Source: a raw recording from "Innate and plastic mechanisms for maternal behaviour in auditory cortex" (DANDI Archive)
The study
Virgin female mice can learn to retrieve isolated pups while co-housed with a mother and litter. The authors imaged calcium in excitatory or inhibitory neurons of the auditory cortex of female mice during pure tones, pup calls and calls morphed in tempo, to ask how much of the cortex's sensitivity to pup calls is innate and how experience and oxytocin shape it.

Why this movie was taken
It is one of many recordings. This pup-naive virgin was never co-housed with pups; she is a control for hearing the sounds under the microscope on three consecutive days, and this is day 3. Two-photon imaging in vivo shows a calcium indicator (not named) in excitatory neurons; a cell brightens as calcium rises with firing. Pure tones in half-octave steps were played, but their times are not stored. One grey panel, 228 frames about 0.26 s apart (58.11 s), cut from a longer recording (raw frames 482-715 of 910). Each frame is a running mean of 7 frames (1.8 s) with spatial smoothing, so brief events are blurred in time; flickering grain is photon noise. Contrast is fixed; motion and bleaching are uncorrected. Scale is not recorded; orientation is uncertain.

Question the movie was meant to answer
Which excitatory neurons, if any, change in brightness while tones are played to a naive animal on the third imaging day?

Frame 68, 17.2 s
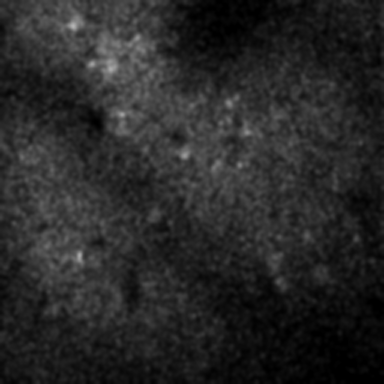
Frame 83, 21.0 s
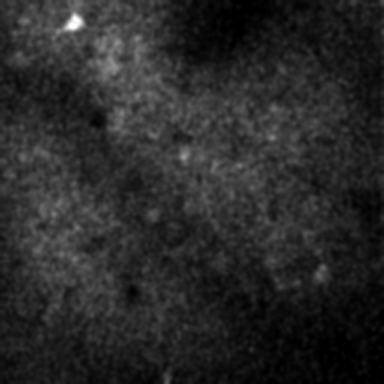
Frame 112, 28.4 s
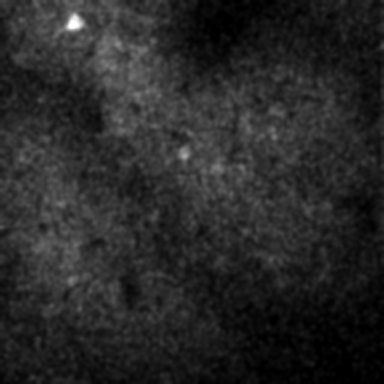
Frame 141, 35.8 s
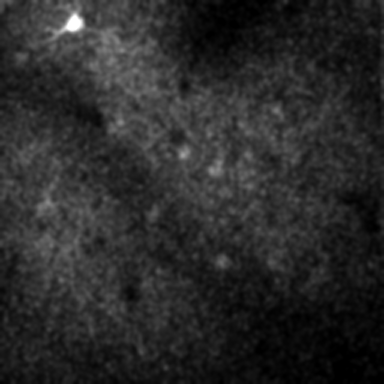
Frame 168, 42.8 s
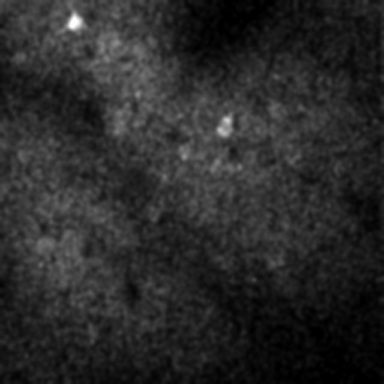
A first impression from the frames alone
The same scattered set of points lights together near 17 s and again near 48 s. Note 14 says the two bracketing points recur, but calls the point beside the brightest neuron a new transient. By eye, a point already lit at that third site at 16.4-17.2 s, in the same seconds as the bracketing pair. All three return at about 48-49 s. A separated group of tiny structures repeating as a set suggests boutons of one axon or dendrites sharing an input, possibly one tone. Only two repeats are visible, and positions are read from contact sheets.

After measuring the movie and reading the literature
Scattered bright points light together twice
In the hearing area of one mouse's brain, three tiny separated spots (and a fainter fourth) brightened together in the same two brief periods about 31 seconds apart, but their relative timing differed between the two, which argues against beads on one nerve fibre firing a single burst; what they are and what drove them is untested.

Small bright points in cortical background imaged with a calcium indicator are usually boutons, spines or dendrites cut by the focal plane. If several brighten together repeatedly, they may belong to one fibre or share an input. The first reader saw three such points return together at about 17 s and 48 s.

What could not be tested comes first: the raw 910-frame traces, the tone times and any anatomy linking the points are unavailable. Cause and identity are therefore open.

The observation itself holds in this clip: 3 of 3 sites in 2 of 2 episodes. A catalogue of brief point events made without choosing sites gives each of them peaks only at frames 65-69 and 190-192 above 4 SD. At a looser level the left point has one solitary peak and the lower point a small bump. The pair returns within about 1.4 display pixels; the left point is offset by about one raw pixel, slightly more than noise. A correlation map seeded by the pair finds the left point and a fainter fourth point as best matches. Motion is sub-pixel and the bulk background does not brighten.

Is it more than chance? Four shared sites exceed both a time-shift control and a shuffle that keeps the population rate (p 0.0025-0.0075) at three thresholds, but not at the most lenient (p 0.6-0.7). Earlier forms of the test were mostly not significant. Two repeats make this suggestive only.

The single-fibre reading fares less well. The left point rises 0.8-0.9 s before the upper point of the pair in the first episode, whichever of eight background corrections is used, and 0.15-0.5 s after it in the second; timing error is about 0.1-0.2 s. The change is firm, a true reversal less so. The left point also doubles while the pair stays level. One synchronous burst in one axon would not do this; a longer spike train with unequal boutons could. The pair stays in step and may be one process. It is not part of the compact cell between the two points, which is silent in the first episode.

I favour loosely shared drive to separate structures, about 55%, with chance at 25%. A repeated tone is possible, not shown. This set is absent from the one same-mouse movie checked, and a similar repeat appears in 1 of 3 other movies, at strict thresholds only.

The nearest paper I opened shows largely shared but sometimes distinct bouton transients on single axons; another shows heterogeneous tone-tuned boutons in auditory cortex. The source paper could not be opened. A real but ordinary observation.

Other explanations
1. One axon or neuron behind all points (about 15%). For: joint events in few windows. Against: spikes reach all boutons within milliseconds (established knowledge), yet L leads T by 0.8-0.9 s in episode 1 under all 8 background corrections and does not in episode 2; L doubles while T and B stay level. Not excluded: a longer spike train with differing bouton gain. For T+B alone one shared process remains possible (2 of 2 events, onsets within about 1 frame).
2. T and B are dendrites of compact cell C between them (under 5%). Against: C is silent in episode 1, and T and B are silent at C's largest event, frames 212-228. C is active in episode 2 (onset 184), so that episode alone does not separate them.
3. Chance overlap of unrelated spots (about 25%). For: two repeats; p up to 0.94 in some versions; overlapping busy windows. Against: p 0.0025-0.0075 in both nulls at thresholds 4 and above.
4. Motion, focus, display or processing artefact (under 5%). Sub-pixel motion, no field-wide change. See tried_and_rejected for averaging.

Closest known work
Nearest opened: PMC12488484 (passages). Boutons on the same corticostriatal axon share most calcium transients but some have unique ones. Same: small structures with mostly shared transients. Differs: striatum, movement, visible traced axons; here no fibre is seen. 
PMC5614559 (passages opened): thalamocortical boutons in mouse auditory cortex during pure tones are heterogeneously tuned, and similarly tuned axons, or the same axon, can reach far-apart neurons. Same: tone playback, auditory cortex, scattered puncta. Differs: indicator in thalamic axons, known tone times.
PMC12685297 (not opened; abstract): repeats of a sound recruit differing ensembles in auditory cortex; cells, not puncta.
PMC8387235 (passages opened): related pup-retrieval study; passages read were photometry and electrophysiology.
Left as new: only this instance, with a lag that differs between two events; no new principle.

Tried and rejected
Averaging and excerpting: the 7-frame mean blurs events to 1.8 s or more and can make events up to about 2 s apart look simultaneous, so 'together' means within about 1-2 s; it applies equally to every site and so cannot create the lag or the shared positions. Excerpting 58 s out of the 910-frame recording limits the count to two events and could hide others that break the set. 
Background contamination as the cause of the lag: tested with eight corrections, including half-discs facing away from the glow and cell C; the episode-1 lead survives all, the episode-2 lag falls as low as 0.6 frame.
Permutation tests: the first was invalid, because events wrapped round the clip ends; replaced by bounded separation, window-independent detection, noise floor, rate-preserving shuffle. The floor was added after seeing dark-corner noise dominate, so these p values are exploratory and uncorrected for the versions tried; the fixed-window hypergeometric values (0.003-0.009) use windows chosen post hoc. 
Deconvolution was coarse. An onset simulation crashed and was rerun. Neuropil autocorrelation gave no clear tone period.

